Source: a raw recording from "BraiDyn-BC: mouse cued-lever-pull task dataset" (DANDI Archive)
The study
A shared dataset of 25 mice imaged over 15 sessions while water-restricted, head-fixed animals learned to pull a lever with the right forelimb within 1 s of a tone and hold it for water. It was collected to relate cortex-wide activity to movement and to behavioural change during learning.

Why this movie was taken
It is one excerpt of many, not chosen for its content: training day 1, awake male VGluT1-Cre::Ai162 mouse, 109 days old. GCaMP6s in excitatory neurons reports population calcium, not single cells, through intact skull. Olfactory bulbs top, visual cortex bottom, left hemisphere left. Left panel: blue-excited fluorescence, fixed contrast. Right: blue minus violet dF/F (reduces blood-flow signal; some remains on vessels), relative to each pixel's 25th percentile in the clip, -2.3% (black) to +21.9% (white). 199 frames, 0-59.4 s, about 0.3 s apart, each averaging 9 raw frames, so faster events are blurred. No scale. Tones (0.2 s): 3.8 s (successful pull, water 4.6 s), 13.8 and 40.6 s (pull too short, no water). Licks: 4.1-6.8, 14.0-16.0, 40.8-42.6 s. Main pulling bouts: 4.5-8.8, 14.4-16.9, 20.5-21.9, 24.6-27.7, 41.0-42.4, 50.3-54.0 s, plus briefer pulls.

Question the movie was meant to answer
Does dorsal cortical activity change around tones, pulls, licking or water, or at other times, and where?

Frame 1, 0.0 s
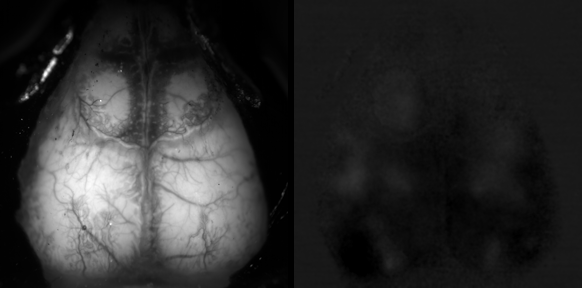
Glutamatergic neurons across the dorsal cortex are filmed here through the intact skull, from the dim olfactory bulbs through frontal motor areas and somatosensory cortex to visual cortex. When these cells fire, calcium enters and binds GCaMP6s. Each pixel pools many cell bodies, dendrites and axons, weighted toward the superficial layers, and because the indicator decays over a second or so, brief spiking appears as a smooth swell. In other work, forelimb movement and licking engage motor and somatosensory cortex and often spread widely through long-range, callosal and thalamocortical connections. The experiment asks which areas respond to tone, pull, lick and water on the first training day, when the tone probably carries little learned meaning.

The cortex is now quiet, nearly four seconds before the first tone and outside any listed lick or main pulling bout. Most of it sits near or slightly below each pixel's low reference level. Faint elevations remain over left frontal cortex, lateral and more medial parts of the left, probably somatosensory, cortex, a broad right central region and small posterior patches on both sides. The left posterolateral cortex, probably visual, is the lowest. This patchiness fits ongoing spontaneous activity, though residual blood-flow signal could contribute, and one frame cannot show its direction of change.

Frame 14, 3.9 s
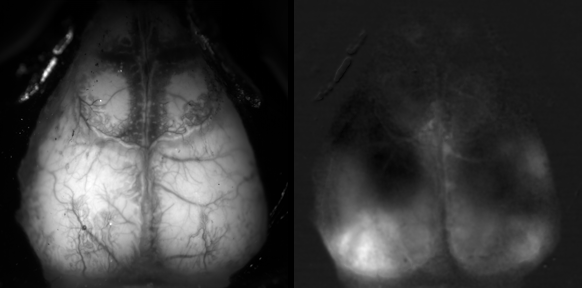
Excitatory populations across the cortex passed through a spontaneous cycle, and then left posterolateral, probably visual, cortex began a strong rise just before the tone. Frontal areas of both hemispheres and posterior cortex rose together by 1.2-1.8 s, joined by anterolateral strips on both sides, with no listed tone or lick. The frontal rise was nearly symmetric, while visual cortex was about twice as active on the right; shared callosal or thalamic drive is plausible, perhaps with arousal. Frontal activity then faded, while right visual cortex stayed active until about 2.7 s and declined by 3.3 s.

The left visual region, lowest at the start, climbs from about 3% at 3.3 s to 10% at 3.6 s, in a frame that almost entirely precedes the tone (3.8 s), and reaches about 18% at 3.9 s, with a weaker rise on the right. The tone therefore cannot have started it, although it may have added to it; arousal, eye movement or visual input could contribute. Medial central cortex, probably limb sensorimotor, remains low, especially on the left, so no clear pull-related activation has appeared there. The midline vessels brighten sharply, so the midline signal is not clearly neuronal.

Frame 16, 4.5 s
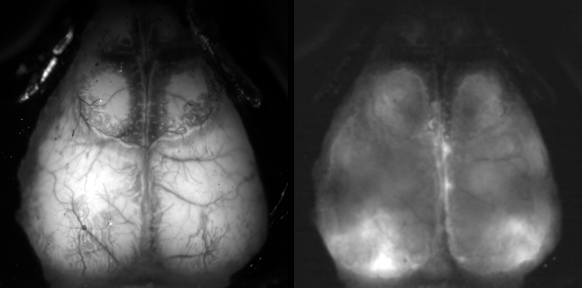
Excitatory populations across nearly the whole dorsal cortex have become active together, adding a broad rise to the earlier visual activity. Between 3.9 and 4.2 s, both frontal areas brighten and the dark central sensorimotor regions fill in. By 4.5 s right posterolateral, probably visual, cortex nearly matches the left, where the strongest signal has shifted toward the posterior edge and midline.

The broad rise follows the tone, coincides with licking onset (4.1 s) and precedes water (4.6 s), so reward delivery cannot have started it. Arousal, lick preparation, forelimb movement and sound could all contribute, probably through thalamic, callosal and neuromodulatory input. Frame averaging cannot separate them.

Left central cortex, opposite the pulling limb, does not lead; discrete patches are clearer in right central cortex, so activity is not specific to the right forelimb. The brightest midline spots follow large vessels, so residual blood-flow or motion signal probably contributes there.

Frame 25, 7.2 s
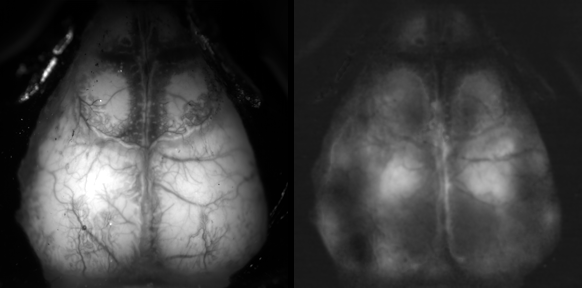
Activity in the excitatory populations shifts from visual to central sensorimotor cortex as the mouse pulls and drinks. Paired medial patches, probably limb or trunk somatosensory cortex and adjoining motor cortex, emerge by 4.8 s, first clearer on the right, and are strong by 5.4 s. More anterolateral sensorimotor areas and frontal cortex also rise, then fade from about 6.0 s while licking continues to 6.8 s. The medial pair dims only slightly and dominates at 7.2 s, with pulling still under way.

This persistence fits limb or postural feedback better than licking alone, although GCaMP6s decay carries some signal forward. Near-symmetry argues against an exclusively right-forelimb response; whole-body movement and callosal or thalamic drive are plausible.

Right visual activity falls early, while a left posterior focus lasts until about 6.3 s. Left lateral and posterolateral cortex then darken, through reduced firing or residual blood-flow signal. The olfactory bulbs brighten faintly, possibly with sniffing, but motion or blood flow could contribute.

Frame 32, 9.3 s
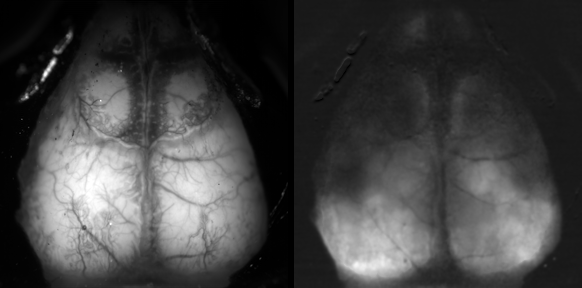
Excitatory populations in posterior, mostly visual, cortex of both hemispheres switch on abruptly at 9.3 s, while sensorimotor activity is winding down. The medial central pair stays strong at 7.5 s, then fades through 9.0 s as frontal cortex dims, spanning the end of pulling (8.8 s); the right patch outlasts the left and is still clearly raised. By 8.4 s, smaller foci light up along the anterior border of left visual cortex and at its posterior edge, with a lateral band on the right. These weaken by 9.0 s while the left visual core stays low.

Within the next 0.3 s the core and its borders jump together by more than 10%, strongest at the left posterior edge, so the earlier border foci do not clearly seed this event. Such a rapid, areal rise fits neuronal recruitment better than slow blood flow. No listed tone, lick or pull accompanies it, so the similar visual activation at 3.9 s need not have been evoked by the tone. The load sensor averages below its session mean at 8-10 s, although that span still includes the end of pulling, so a large body movement is an unlikely trigger; an eye movement or an arousal shift remains possible, but neither is measured.

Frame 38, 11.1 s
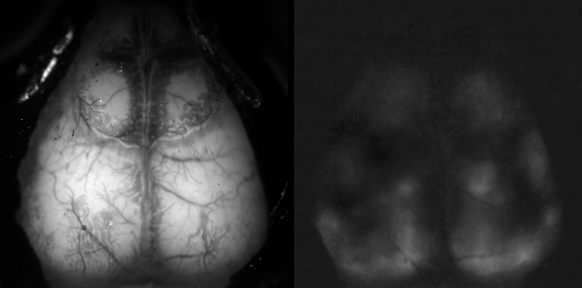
Visual-cortex populations fire a brief, strong burst, then fall back to a sparse, quieter pattern. The left visual area peaks at 9.6 s, reaching the top of the display range, so its true peak is hidden, and is still strong at 9.9 s. The right rises less, mostly near its posterolateral edge. This asymmetry would fit unequal input from the two eyes, but visual input was not measured. The signal drops by about half by 10.2 s, suggesting that firing stopped soon after the peak and GCaMP6s then decayed. The olfactory-bulb signal has been declining since 8.4 s, before the burst began, and the load sensor records very little body movement at 10-12 s, so neither ties the burst to a movement episode; an arousal shift or eye movement is still possible.

As the left core dims, its medial and lateral borders stay active, probably higher visual areas around primary visual cortex. Paired medial central foci, probably limb or trunk cortex, also persist, the right one larger. From 10.5 s frontal cortex rises weakly on both sides, and a right lateral strip joins by 11.1 s. With no listed tone, lick or main pull, this looks like spontaneous, partly bilateral activity.

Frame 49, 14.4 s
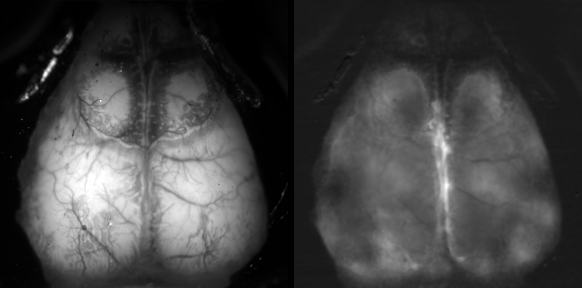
Excitatory populations repeat the earlier sequence: a visual burst before the tone, then a cortex-wide rise around licking and pulling. Both visual areas activate by 12.3 s and peak near 12.6 s, strongest in the left core, while central sensorimotor cortex stays low. By 13.2 s they have largely faded and the olfactory bulbs brighten. With no listed tone, lick or pull, this second untriggered burst strengthens the case that the 3.9 s activation was not tone-evoked. The load sensor gives only one average for 12-14 s, which includes the tone, so it cannot say whether the mouse moved during the burst.

At 13.8 s, as the tone starts, frontal and central cortex remain low. By 14.1 s, as licking begins (14.0 s) and before the main pulling bout (14.4 s), frontal, lateral and central populations have already risen on both sides, and by 14.4 s they rise further. No water comes on this trial, so reward is unnecessary; sound, arousal, licking and pull preparation remain possible. The bilateral pattern again lacks right-forelimb specificity. The midline sinus and its tributaries brighten before this broad rise, so that signal is probably vascular or motion-related.

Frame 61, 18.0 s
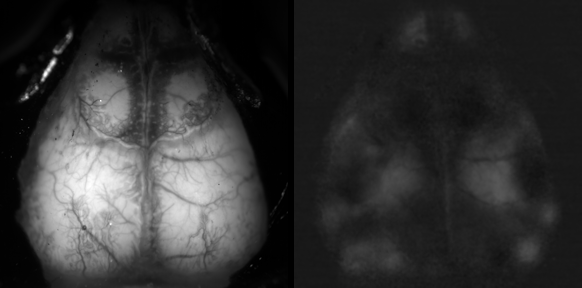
Excitatory populations repeat the first trial's sequence, from a cortex-wide rise to a paired central sensorimotor pattern, this time without water. At 15.0 s frontal, lateral and central cortex are all raised and left posterior visual cortex is strongest. The medial central pair, probably limb or trunk cortex, then emerges and dominates by 16.2 s, just after licking ends (16.0 s), while frontal activity declines. The pair stays strong at 16.8 s, larger on the right, and fades by 18.0 s, after the pulling bout ends at 16.9 s.

Reward and licking are therefore not needed to sustain this pattern. Pulling, posture and the resulting somatosensory feedback fit better: the load sensor shows vigorous body movement at 14-16 s that continues, more weakly, at 16-18 s. The final fade is compatible with firing stopping and GCaMP6s clearing. The pair still does not favour the hemisphere opposite the pulling limb.

The olfactory bulbs brighten by 16.2-16.8 s, probably with sniffing, and outlast the frontal signal. The midline vessel signal fades as this movement wanes, supporting a motion or vascular contribution. Small posterior and lateral foci persist at 18.0 s as frontal cortex falls quiet.

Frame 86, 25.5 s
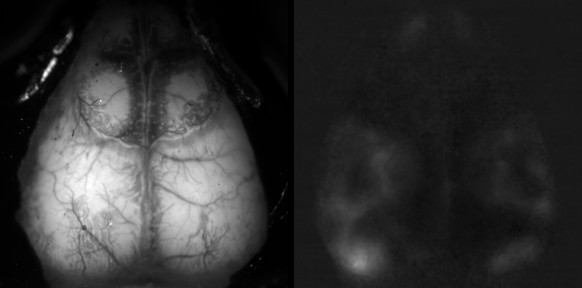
Excitatory populations respond only modestly to two pulling bouts without tone or licking, while visual cortex keeps activating between and before them. The medial central pair collapses by 19.2 s. Visual activity then favours the right hemisphere, leaving a compact right posterolateral focus at 20.4 s while most other cortex is low. Within the 20.5-21.9 s bout, central cortex rises from 20.7 s and an anterior-central focus, probably forelimb cortex, comes to favour the left, at about 5% against 2.5% on the right by 21.3 s. Lateral, probably somatosensory, cortex rises on both sides by 21.6 s, with weaker frontal activity and brighter olfactory bulbs. Most of this fades by 23.1 s, leaving faint central patches.

At 24.3 s, just before the next bout, visual cortex is active again, now strongest on the left, with weak paired posteromedial patches, perhaps retrosplenial cortex. At 25.5 s, during pulling, the left visual focus persists and somatosensory rims appear around dimmer centres, again stronger on the left, but frontal cortex barely responds.

Pulling alone therefore does not reliably evoke the strong medial pair or the cortex-wide rise, but it does bring out a weak response in the hemisphere opposite the pulling limb. The load sensor stays near its session average, well below the trials, so movement vigour may explain much of the difference; tone, licking and arousal could add to it. The side switching in visual cortex suggests changing visual or internal drive.

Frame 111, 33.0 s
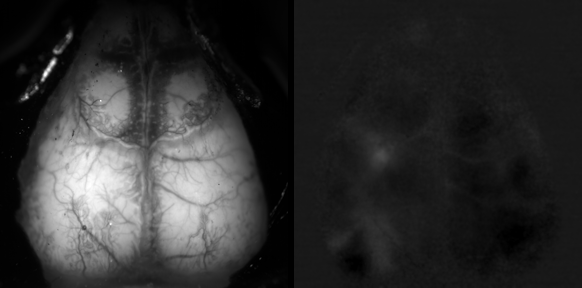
Excitatory populations now show a strongly left-leaning sensorimotor response to pulling, then alternate between two largely opposed patterns. During the bout, left central cortex, probably forelimb somatosensory, leads at 26.7 s and peaks near 27.3 s at about 10%, roughly twice the right. By 27.9 s, just after pulling ends, both sides are fading and left visual cortex is dark. This is the clearest central response so far to favour the hemisphere opposite the pulling limb, strengthening the weak lean of the previous bouts. The midline vessels that brighten at 26.7 s probably reflect movement or blood flow.

Central cortex falls low by 28.8 s. At 30.3-30.6 s medial frontal, visual and probably retrosplenial cortex are raised on both sides while central cortex stays dark, just before a brief recorded pull. As that pull runs (30.8-31.6 s) the pattern reverses: the olfactory bulbs brighten, perhaps with sniffing, and a compact left central focus reaches about 7% at 31.5 s. It falls to 1% by 32.4 s and returns at 33.0 s with another brief pull (32.9 s), as the right hemisphere stays quiet. Right-forelimb movement or its sensory feedback is therefore the likeliest drive for this focus. A short-lived patch along the medial side of left visual cortex also flashes at 32.7 s while the core stays dark.

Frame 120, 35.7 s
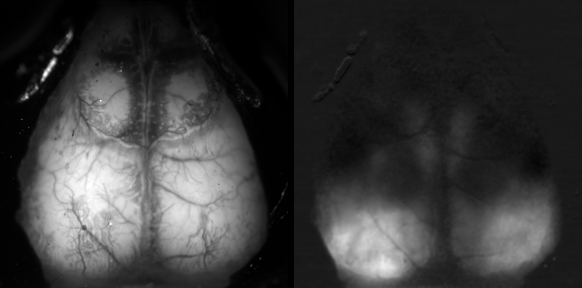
Excitatory populations in visual cortex of both hemispheres fire together abruptly at 35.7 s, after a period dominated by left sensorimotor cortex. The compact left central focus, probably forelimb somatosensory cortex, pulses rather than persists: it peaks at 33.3 s just after the brief pull at 32.9 s, sinks by half at 33.9 s, and peaks again at 34.5 s during another brief pull (34.1-34.7 s), when it spreads medially with weaker right central and lateral activity. Each pulse follows a pull within a frame or two while the matching right site stays near 1% or lower, so right-forelimb movement or its feedback is the simplest explanation.

This activity fades by 35.4 s while rims around visual cortex light up on both sides and the left core stays dark. Similar rim patches also come and go at 33.9-34.2 s without filling the core, so they do not reliably announce a burst. Within 0.3 s core and rims rise together by more than 10%, strongest on the left, and paired medial frontal strips rise while lateral cortex anterior to them is low. With no lick, the last pull 1 s earlier and the next tone 5 s away, arousal or eye movement is likelier than a task event; the load sensor, averaging 0.7 of its session mean at 34-36 s, shows no large body movement.

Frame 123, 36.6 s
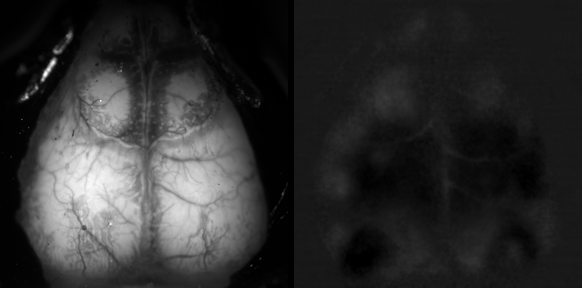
Excitatory populations turn the visual burst into a brief anterior-posterior event, then fall nearly silent within a second. By 36.0 s both frontal areas have switched on and lateral cortex has risen, while visual activity has begun to fade and paired medial central areas, probably limb or trunk sensorimotor cortex, stay low. A brief pull is recorded at 36.2 s, within the span this frame averages, so preparation or execution of that movement may account for the frontal jump. The order, visual first and frontal about 0.3 s later, could therefore reflect two overlapping events, as well as corticocortical spread or a shared thalamic or arousal drive.

By 36.3 s all these areas are dimming, and the visual cores empty before their borders, leaving the left core darkest at 36.6 s. Weak frontal, left lateral and left central foci remain, so this pull leaves little trace in forelimb cortex. Firing probably stopped near the peak, perhaps through recruited inhibition or withdrawal of the drive. The visual fall, to below reference in 0.9 s, is steep for GCaMP6s clearance alone, so residual blood-flow signal or motion may deepen it; vessels now stand out brighter than the cortex.

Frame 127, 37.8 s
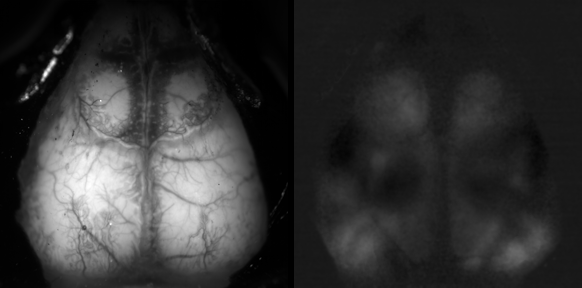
Excitatory populations fall further into a trough and then recover within about a second, ending in another visual burst with no listed tone, lick or main pull. At 36.9 s most central, lateral and left visual cortex is at or below its reference level, consistent with a widespread pause in firing plus some residual blood-flow signal. Separate foci in right posterior cortex, probably higher visual areas, light up and strengthen by 37.2 s, then weaken at 37.5 s.

Both frontal areas brighten steadily from 37.2 s, and a small left central focus, probably forelimb somatosensory, emerges by 37.5 s. By 37.8 s the left visual core has switched from darkest to active within one frame, while the right fills in and is strongest. Lateral strips anterior to them stay low.

Frontal cortex rises before this bilateral visual burst, reversing the earlier order. That weakens a fixed visual-to-frontal spread and favours shared, fluctuating thalamic or arousal drive, though eye movement was not measured. The vessels no longer stand out, so vascular signal is unlikely to explain this burst.

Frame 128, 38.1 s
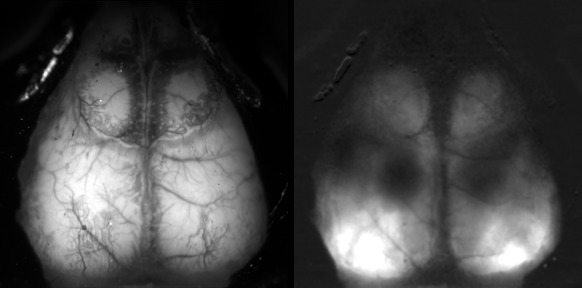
Excitatory populations in visual cortex escalate the new burst into one of the strongest events so far, and midline areas join in. Within 0.3 s the left visual core overtakes the right and reaches the top of the display range, while the right peaks in a smaller posterolateral focus. Probable retrosplenial cortex and a strip beside the midline rise on both sides, and frontal cortex brightens further.

The medial central pair, probably limb or trunk sensorimotor cortex, stays near its reference level, most distinctly on the left, and the small left central focus no longer stands out. This sparing argues against a uniform brain-wide artefact and repeats the visual-midline versus sensorimotor opposition of 30.6 s. Vessels are now dark lines across bright tissue, so the rise lies mainly in the cortex.

The tone is still 2.5 s away, and no lick or pull is listed. The load sensor stays well below its session average at 36-40 s, so the burst arises in a still mouse; a change in internal state, an eye movement or visual input is likelier than body movement. In other work, saccades drive mouse primary visual cortex through a non-visual pulvinar input as well as through the retina [PMC9534749], but eye position was not measured here.

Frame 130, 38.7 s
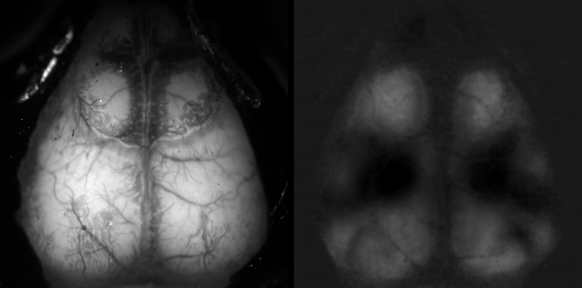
Excitatory populations in visual cortex end their burst almost at once, while both frontal areas outlast it and central sensorimotor cortex drops into a deep trough. Visual activity falls sharply by 38.4 s and is weak by 38.7 s, with a faint left core and separate right posterior patches. The frontal areas peak about 0.3 s after visual cortex, as lateral strips briefly rise, then fade only slightly and become the most active regions. Frontal cortex therefore began rising first but peaked later, which again fits shared drive with different regional time courses better than simple spread.

The medial central pair, probably limb sensorimotor cortex, reaches the display floor on both sides, with the trough extending laterally. Reduced firing during stillness, perhaps with local inhibition or withdrawn thalamic drive, is plausible and fits the low load-sensor reading at 38-40 s; residual blood-flow signal could deepen it. No listed task event accompanies this change, and the tone is still about 2 s away.

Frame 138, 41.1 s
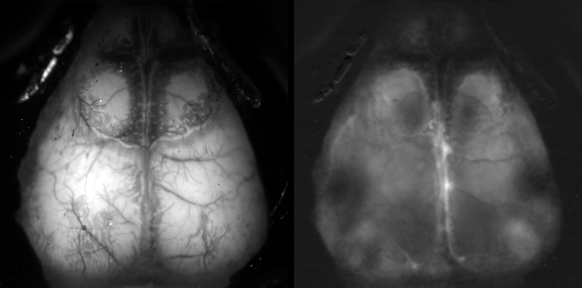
Excitatory populations in frontal cortex fire a second, larger burst and then fall almost silent before the third tone, after which both hemispheres rise together. Frontal areas brighten again at 39.0 s and peak at 39.3 s at about 11% on both sides, above their level during the visual burst, while the sensorimotor trough stretches laterally and visual cortex is weak. No tone, lick or pull is listed and the load sensor is low, so this is a frontal event of its own, probably spontaneous. By 39.6 s the trough has partly filled. Frontal activity collapses by 40.2 s, leaving a small left central focus, probably forelimb somatosensory cortex, and a fading right posterolateral visual focus.

From this quieter baseline, the tone at 40.6 s is followed by a broad rise at 40.8 s, as licking begins. By 41.1 s, as pulling starts, central sensorimotor cortex is active on both sides, slightly stronger on the right, while posteromedial frontal and lateral patches lag. This third rise needs neither water nor an immediately preceding visual burst, and again lacks right-forelimb specificity; sound, arousal and lick or pull preparation remain entangled.

Midline vessels brighten by 39.6 s, before the tone, suggesting blood flow or slight movement there.

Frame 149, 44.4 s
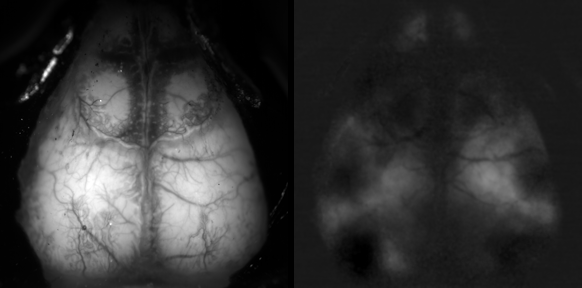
Excitatory populations repeat the no-water sequence, a cortex-wide rise narrowing to a paired central sensorimotor pattern, and now add a posterolateral band. A right anterior-central focus, probably forelimb cortex, leads at 41.7 s, on the same side as the pulling limb. The medial central pair, probably hindlimb or trunk cortex, follows by 42.3 s. Bilateral posture or bracing therefore remains likelier than a purely right-forelimb signal.

The pair stays strong at 43.2-43.8 s, after pulling (42.4 s) and licking (42.6 s) stop, while frontal cortex fades first. The load sensor averages 2.6 times its session mean over 42-44 s, more than during the preceding 2 s, so the body probably keeps moving after the forelimb and tongue stop, and that movement can account for the persistence. By 43.8 s a band runs from each medial patch to the lateral edge, probably through parietal and higher visual areas toward auditory cortex. It comes 3 s after the tone, too late for a direct sound response. By 44.4 s all of this is dimming, the right outlasting the left.

Left visual cortex stays dark except for a medial focus, and the olfactory bulbs brighten, perhaps with sniffing. The midline signal drops away by 43.2 s as the listed movements end, supporting a motion or vascular origin.

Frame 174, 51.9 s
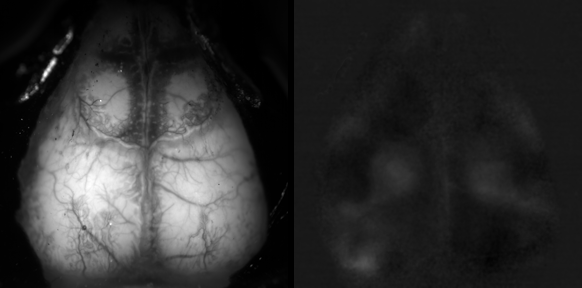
Excitatory populations go quiet after the trial, then show two modest sensorimotor rises separated by a one-sided visual activation. The medial central pair and its posterolateral band fade, with a small rebound at 45.3 s around a brief pull (45.1 s), and are nearly gone by 46.8 s. A further brief pull (47.6-48.4 s) then recruits central and lateral cortex on both sides from 47.7 s while visual cortex stays dark. As it ends, the posterolateral band, probably parietal and higher visual cortex, becomes the strongest part, reaching about 11% on the left at 48.6 s. Midline vessels brighten only near 48.0 s and have dimmed by 48.3 s while the cortex stays raised, so most of this response is probably neuronal.

By 49.2 s a compact left posterior visual focus is very strong, at about 20%, with a more medial strip, while right visual cortex stays low. A focus was faintly active in nearly the same place at 45.6-46.8 s, suggesting recurrent local drive, perhaps from unequal visual input.

During the next bout, the central pair is raised at 50.7-51.3 s, slightly stronger on the left, but has dimmed by 51.9 s though the bout is listed to 54.0 s. The response therefore varies within a bout; movement onset, vigour, pauses between pulls or arousal may matter.

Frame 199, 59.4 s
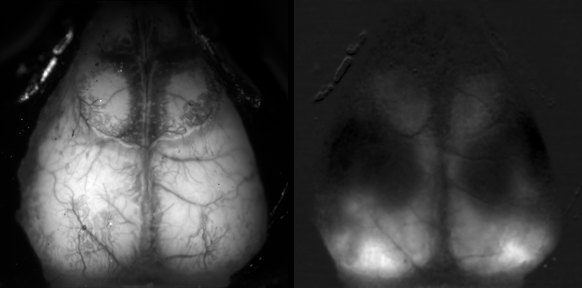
Excitatory populations switch from a sensorimotor state, with visual cortex suppressed, to its near opposite within about 2 s. During pulling the central response recovers, left stronger at 53.1 s, and the medial pair is clear on both sides at 54.3 s, just after the bout, so the low level at 51.9 s was a fluctuation. A brief pull at 55.4 s is followed at 55.8 s by a compact left focus, probably forelimb cortex, while both visual cores are darkest. The focus climbs to about 8% by 56.4 s, against 3% on the right, consistent with right-limb movement or feedback.

Central, lateral and posterolateral areas rise through the next brief pull (56.6 s), and the medial pair peaks at 57.0 s. By 58.2 s central cortex has emptied as visual, probably retrosplenial and frontal areas take over. Visual activity then builds over more than a second, unlike the single-frame bursts, and by 59.4 s both visual cores fire strongly above low central and lateral cortex. Vessels stay dark, favouring a neuronal rise, and the load sensor is at its lowest at 58-60 s, so the pattern emerges in a still mouse. This recurring opposition probably reflects shifting arousal or thalamic drive as the animal alternates between moving and resting, alongside the task.

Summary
Excitatory populations across dorsal cortex move between a few recurring, largely bilateral patterns, probably through thalamic, callosal and neuromodulatory drive; GCaMP6s smooths their firing over about a second. Around the three trials (from about 4, 14 and 41 s) most of the cortex rises together, then activity narrows to a medial central pair, probably limb or trunk sensorimotor cortex (7.2, 16.2, 42.3-43.8 s). The pair follows body movement measured by the load sensor (r = 0.83 over 2 s averages). Pulls without tone or licking recruit sensorimotor cortex more weakly, with a lean to the left hemisphere, opposite the pulling limb (21.3, 25.2, 27.3 s). A compact left central focus, probably forelimb cortex, pulses with successive brief pulls (31.5, 33.3, 34.5 s) and rises again around those at 55.4 and 56.6 s. Between trials, visual cortex fires abrupt bursts (9.3-9.9, 12.3-12.6, 35.7, 38.1 s), often with frontal and probable retrosplenial areas. Frontal cortex outlasts visual cortex at 38.7 s and peaks on its own at 39.3 s, above a deep sensorimotor trough. The movie ends with visual cortex strongly active and lateral-central cortex low (59.4 s).

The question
Partly. Activity rises across both hemispheres around each tone-lick-pull episode, first clearly at 4.2, 14.1 and 40.8 s, as licking starts and before the main pulling bout, then concentrates in medial central cortex. Water is unnecessary, since two unrewarded trials show the same sequence. Tone, lick and pull fall within about 0.7 s, so 0.3 s frames cannot assign the rise to any one of them. Pulling without tone or licking gives smaller, variable sensorimotor responses, usually favouring the left hemisphere. Activity also changes strongly at other times: visual bursts at 9.6, 12.6, 35.7 and 38.1 s, the frontal peak at 39.3 s and the 59.4 s pattern have no listed trigger, and the left visual rise of the first trial begins at 3.6 s, before the tone. Large body movement is an unlikely cause of the 38.1, 39.3 and 59.4 s events, when the load sensor was low. Three trials and residual blood-flow signal limit certainty, and one session cannot show learning.

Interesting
First, visual and sensorimotor cortex sometimes oppose each other (30.6, 38.1-38.7, 59.4 s). The opposition is episodic: outside the trials the two are only weakly anticorrelated (r about -0.2), and during trials they can rise together. It could reflect switching between moving and resting states; in voltage imaging, arousal affects sensory areas differently, depolarising then hyperpolarising primary visual cortex but only hyperpolarising barrel cortex [PMC5883328]. I am fairly confident of the pattern, but not its cause. Pupil, whisker and face video, with recordings in GFP control mice, would test it.

Second, the visual bursts fill the whole area within a frame or so, in a mostly still mouse, and the stronger side varies. Border patches sometimes precede them (35.4 s) but also flicker alone (32.7, 34.2 s), and at 37.8 s the core leads, so a border-to-core spread is not established. Eye movements, visual input or internal state could drive the bursts; saccades reach mouse visual cortex partly through a non-visual pulvinar input [PMC9534749]. Epileptiform events known from some GCaMP6 lines fit poorly, being brief and mainly anterolateral [PMC5604087]. Confidence in the cause is low. Eye tracking, in light and darkness, with faster imaging and retinotopic mapping, would help.

Third, movement appears in two forms: a bilateral medial pair that scales with whole-body movement and outlasts pulling and licking (43.2-43.8 s), and a small left focus that pulses with brief right-limb pulls. Bracing and forelimb feedback, respectively, are plausible. Confidence is moderate about timing and low about cause, because brief pulls by the same mouse on training day 10 gave mostly bilateral responses. Limb tracking and somatotopic mapping could test this.

